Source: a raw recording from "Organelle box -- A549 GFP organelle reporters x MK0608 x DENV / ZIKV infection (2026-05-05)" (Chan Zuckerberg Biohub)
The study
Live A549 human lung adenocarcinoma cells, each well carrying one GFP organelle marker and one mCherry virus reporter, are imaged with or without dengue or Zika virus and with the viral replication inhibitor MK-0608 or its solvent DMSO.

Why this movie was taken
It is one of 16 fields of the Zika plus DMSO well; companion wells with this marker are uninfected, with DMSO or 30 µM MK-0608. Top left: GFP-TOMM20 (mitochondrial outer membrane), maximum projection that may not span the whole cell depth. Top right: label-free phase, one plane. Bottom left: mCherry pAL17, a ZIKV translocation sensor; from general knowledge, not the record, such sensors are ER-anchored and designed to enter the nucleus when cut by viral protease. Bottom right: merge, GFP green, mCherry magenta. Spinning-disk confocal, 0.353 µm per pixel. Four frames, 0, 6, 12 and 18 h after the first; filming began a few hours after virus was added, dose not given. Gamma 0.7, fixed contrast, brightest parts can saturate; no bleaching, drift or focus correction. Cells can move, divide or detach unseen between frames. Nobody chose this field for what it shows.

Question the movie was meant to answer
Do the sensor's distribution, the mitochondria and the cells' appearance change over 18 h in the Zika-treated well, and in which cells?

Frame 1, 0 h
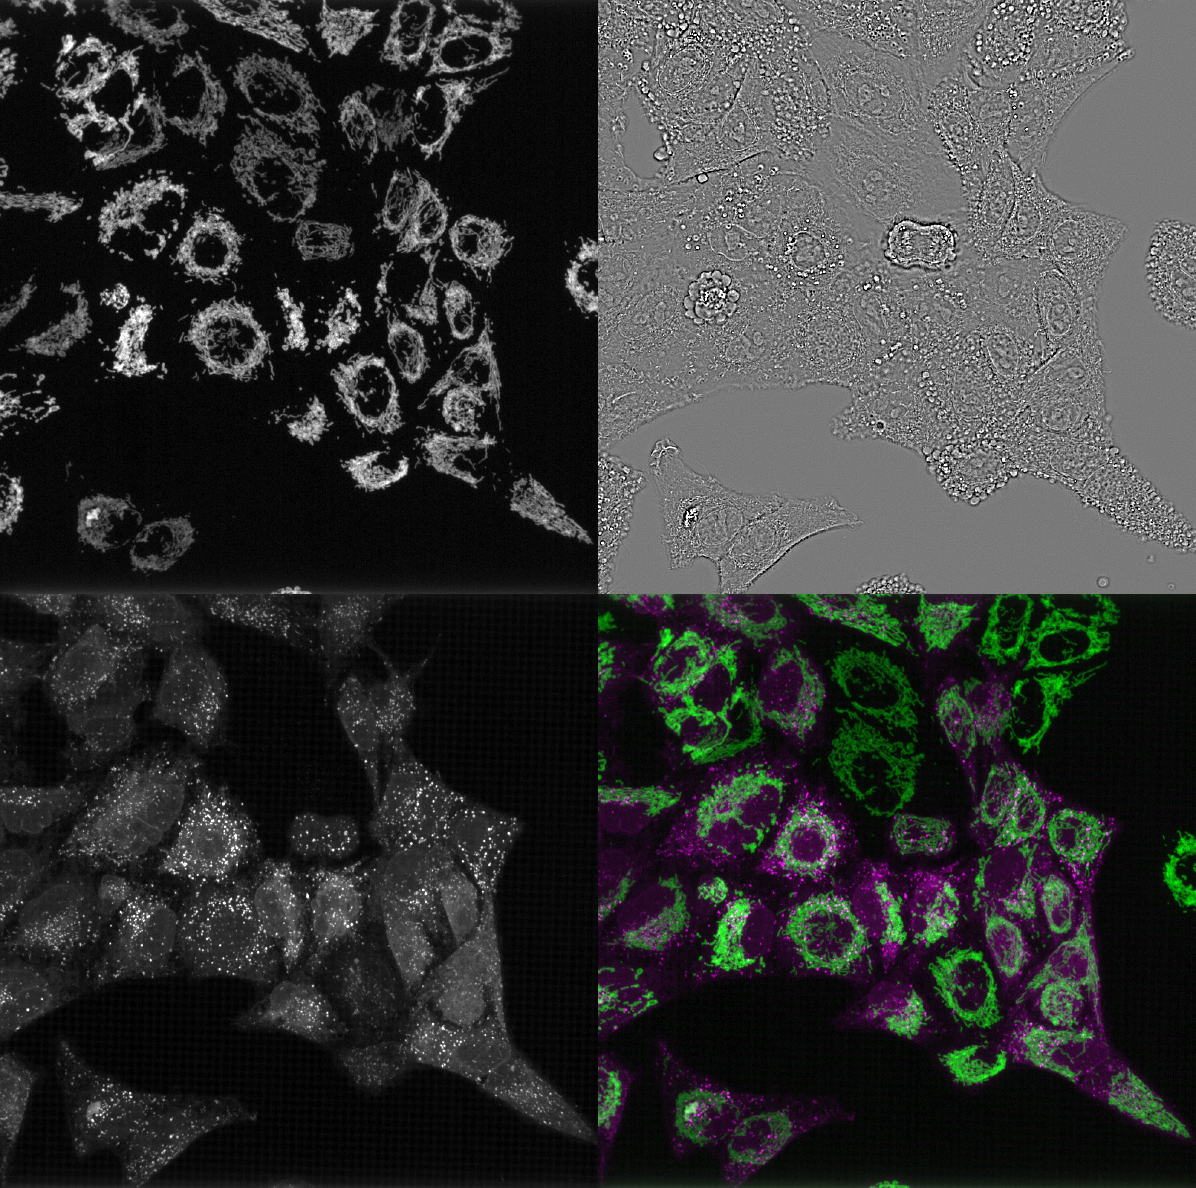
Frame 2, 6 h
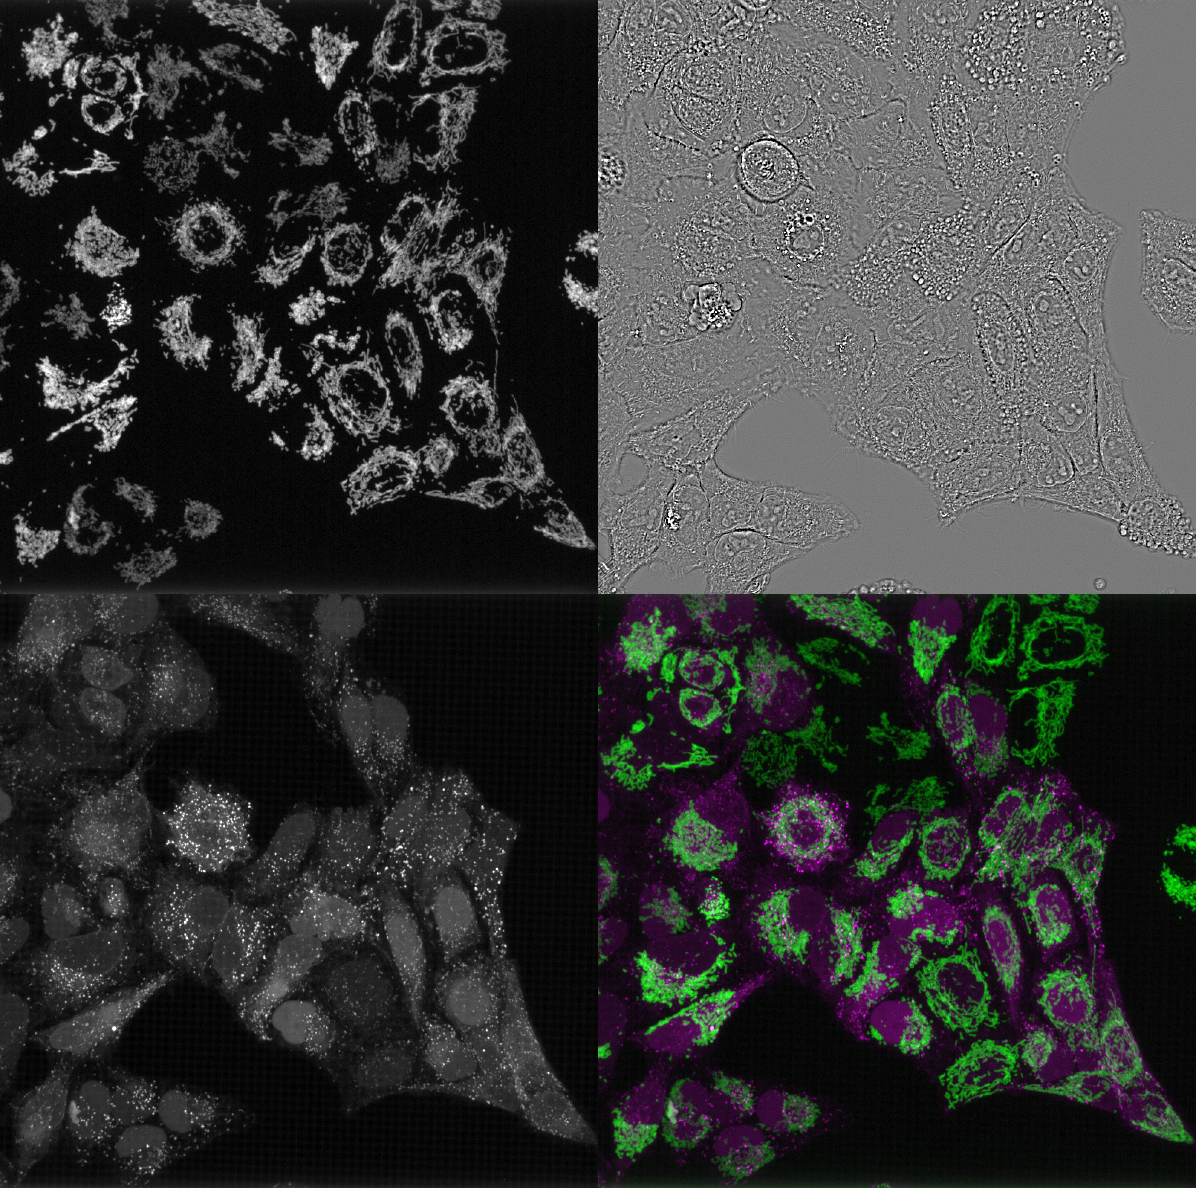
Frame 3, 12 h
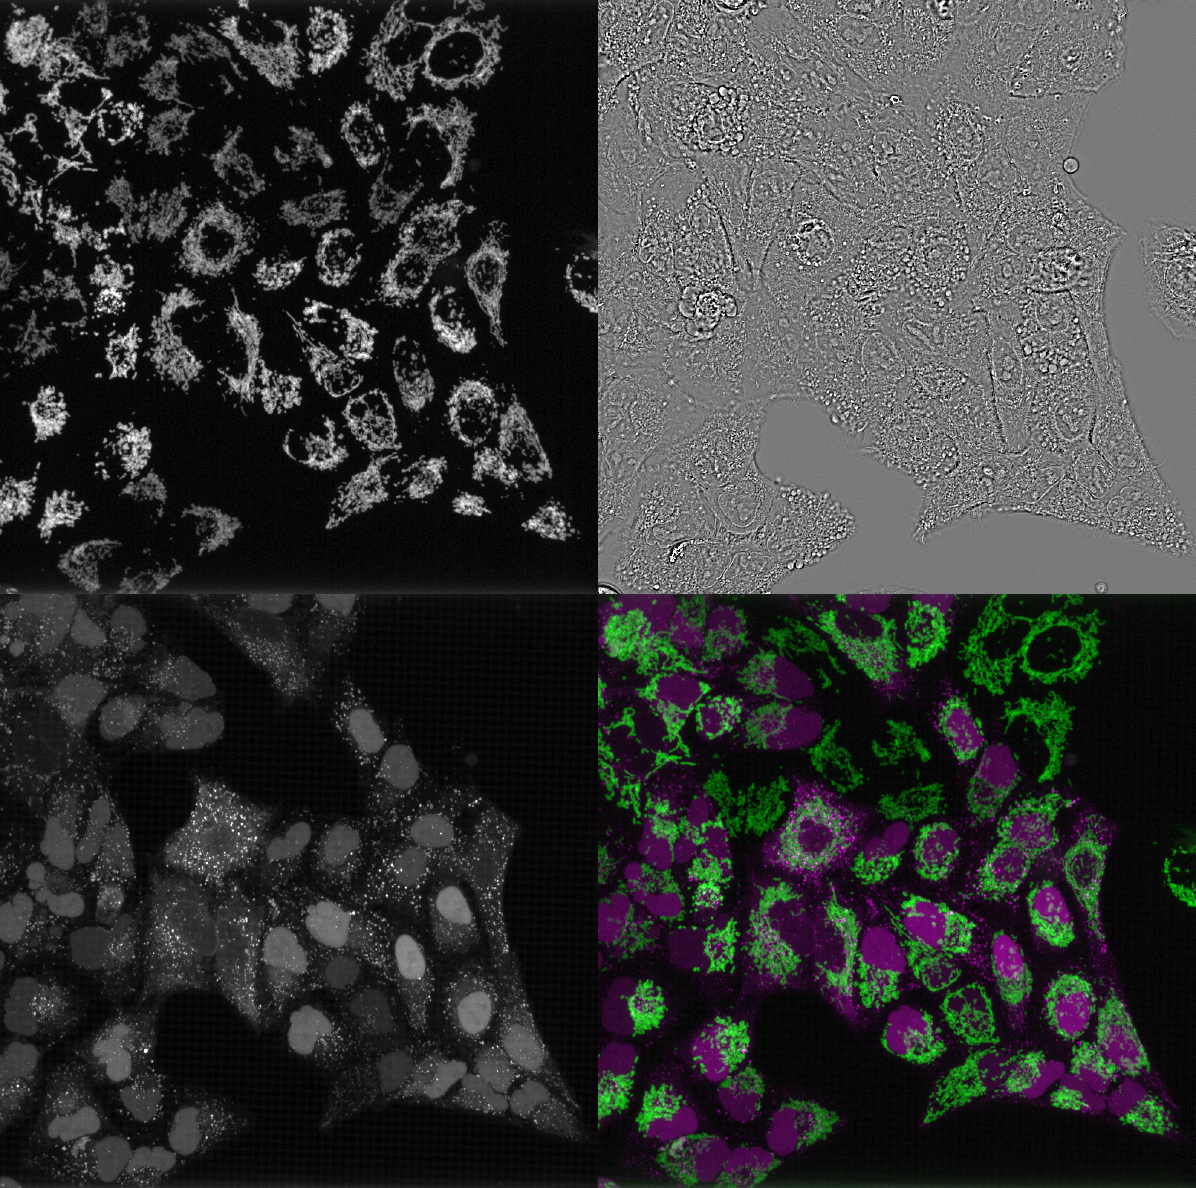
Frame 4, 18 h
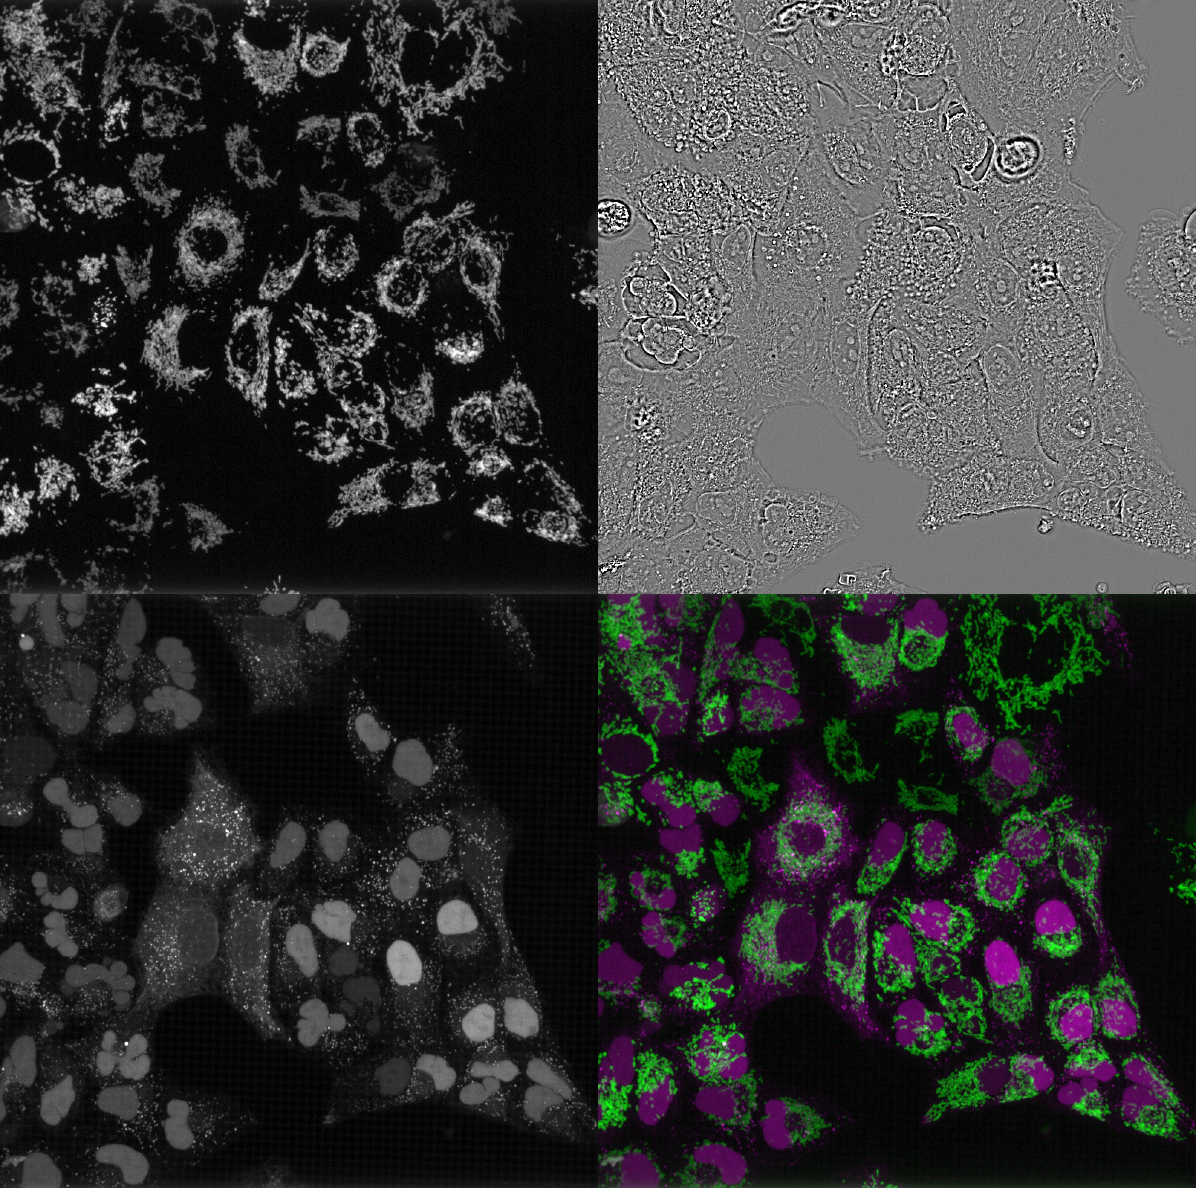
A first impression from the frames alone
Nuclear lobing is regional and does not follow sensor brightness. Seen: by 18 h many left-side nuclei are kidney-shaped or multilobed, while the brightest right-centre nuclei remain smooth ovals. Inference: if nuclear mCherry simply tracked infection load and load drove lobing, the brightest nuclei should be the most deformed. Uneven sensor expression breaks that comparison, so lobing may be a separate readout: infection age, a one-sided replication mass, cytoskeletal force, local crowding or failed division. The left-right difference suggests a local or clonal influence. The cause is not shown.

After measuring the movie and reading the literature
Zika-infected nuclei turn lobed in local patches
In one Zika-treated well, 37 of 92 measured lung-cell nuclei were kidney-shaped or lobed at 18 hours, mostly on one side of this field (12 of 17 against 2 of 22), and how strongly a nucleus glowed with the infection reporter did not predict its shape.

Limits first: the cause cannot be tested here, because viral load, replication compartment, cytoskeleton and DNA are unlabelled, depth is flattened, and all Zika fields come from one well.

Seen. Zika-treated A549 cells move the mCherry sensor into the nucleus, and many nuclei then fold. In this field at 18 h, 12 of 17 sensor-filled nuclei on the left are lobed against 2 of 22 on the right (p=0.00016). The split survives other thresholds and cuts, brightness matching and removal of the brightest nuclei. At 12 h it is 7/18 v 5/20, not significant. The cut was chosen after seeing the field.

Across four Zika fields 37 of 92 nuclei are lobed. In two uninfected fields no obvious multilobed nucleus was seen, by eye only, because the uncut sensor does not fill the nucleus.

Sensor. Solidity is unrelated to nuclear/cytoplasmic ratio in 4 of 4 fields and to brightness when pooled (rho 0.09, n=92). Very bright nuclei are not lobed (0/9), but they lie mostly in this right-hand sheet, and in F_4_15 the brightest third is 4/4 lobed. None of this shows that viral load is irrelevant: a fully cut sensor saturates as a readout (inference).

Locality. Neighbouring nuclei share shape in 3 of 4 fields, this one included; a straight split appears in 2 of 4.

Inferred. A one-sided perinuclear mass could bend the nuclei. Hollows hold about 1.8 times the mitochondrial and sensor signal of the outer ring (n=29), but closeness to the nucleus may explain that, and in this field lobed nuclei have less mitochondrial signal around them overall (rho 0.47). Nearest print, PMC8699624, reports Zika nuclei 'typically distorted into a concave bean-like shape' beside the viroplasm. PMC13288479 reports one-sided vimentin-caged vesicles in A549, and PMC11647624 vimentin in hollows of lobulated nuclei without virus.

Why the left? Earlier conversion is not supported, though coarsely tested. Crowding is not supported. Larger left nuclei at 12 h hint at cell state or clone. Late decline may explain chain-like nuclei, but phase texture does not track shape cell by cell. Flattening of depth could fuse or exaggerate lobes; phase bubbles argue against it for the clearest cases.

Verdict: the observation is real and the kind is known. What is left as new is modest: multilobing that is patchy and not read by sensor brightness. Decisive test: DNA, lamin, vimentin and dsRNA stains in 3D, several wells, tracking from 0 h, with infected MK-0608 cells.

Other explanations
These overlap; percentages are not exclusive.
1. Infection age (15%): against, N/C equal at 12 h and not different at 6 h. But N/C is coarse, its cytoplasm ring can include background, and conversion can saturate, so earlier infection is not excluded.
2. Clone or cell state (30%): left nuclei were larger at 12 h (187 v 145 square microns, p=0.0006); solidity falls with area pooled (rho -0.36, p=0.0004). Area may be inflated by merged outlines. Region remains after brightness, area and neighbours (-1.03 [-1.67,-0.30]), but nuclei were treated as independent.
3. Crowding (10%): against, lobed nuclei have fewer labelled neighbours (rho 0.44, p=0.005); phase confluence unrelated. Both measures are crude.
4. Dying or rounding cells (25%): left phase texture is higher (53 v 43) and two left clusters look blebbed. Against: no cell-by-cell link in any of four fields (rho -0.12, 0.30, 0.37, -0.18).
5. Failed division (10%): some fissured pairs fit. One left nucleus seems to go from notched to a chain of lobes without division, followed by eye across 6 h gaps, so weak.
6. Bright nuclei protected (10%): above 80, 0/9 lobed v 37/83 (p=0.01), mostly from this right-hand sheet. Against: in F_4_15 the brightest third was 4/4 lobed, and pooled rho is 0.09, p=0.40.
7. Chance or selection (15%): the field was picked after being seen; straight split repeats in 1 of 3 fields.
8. Flattening of depth (10%): overlap or tilt mimicking lobes; not tested. Phase bubbles argue against it for the clearest cases.

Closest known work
Nearest, PMC8699624 (opened): in Zika infection at 24 h the nucleus is 'typically distorted into a concave bean-like shape adjacent to the viroplasm'. Same: concave nuclei beside a perinuclear mass. Left as new: chains of lobes, local patches, and no dependence on sensor brightness or N/C; none of these is in the passages read.
PMC13288479 (opened): Zika and West Nile vesicles gather one-sidedly in vimentin cages in A549; no nuclear-shape result in the passages read.
PMC11647624 (opened): vimentin at concavities of lobulated cancer nuclei, no virus.
PMC10754076 (opened), PMC13517270, PMC10766649, PMC9640912, PMC5915449: Zika or dengue compartments, cytoskeleton or reporter; no nuclear-shape result in the passages read.
PMC12968617 (abstract only): vimentin cage in dengue and Zika.

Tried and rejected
Automatic component-tree segmentation merged touching nuclei and picked cytoplasm; replaced by hand seeds with watershed. Poor outlines (main 41; other2 2, 24; other3 5, 4; other4 6, 7, 9) were dropped; the last three include overlapping lobed nuclei, so that field is weakened; nuclei cut by the frame were also dropped. 'Brighter is rounder' as a rule: rejected. The bright/dim lists for other fields in a check did not drop poor outlines and are not used. Control solidity: not measured, because the uncut sensor does not fill the nucleus. Per-cell 0 h expression and conversion time were not tracked; only half-field means (left 19.1, right 21.5 at 0 h). Phase foreground filled 87% of the field, too coarse for density. MK-0608 wells, uninfected, were not opened. Only 4 of 16 Zika fields and 2 of 16 uninfected DMSO fields were opened.

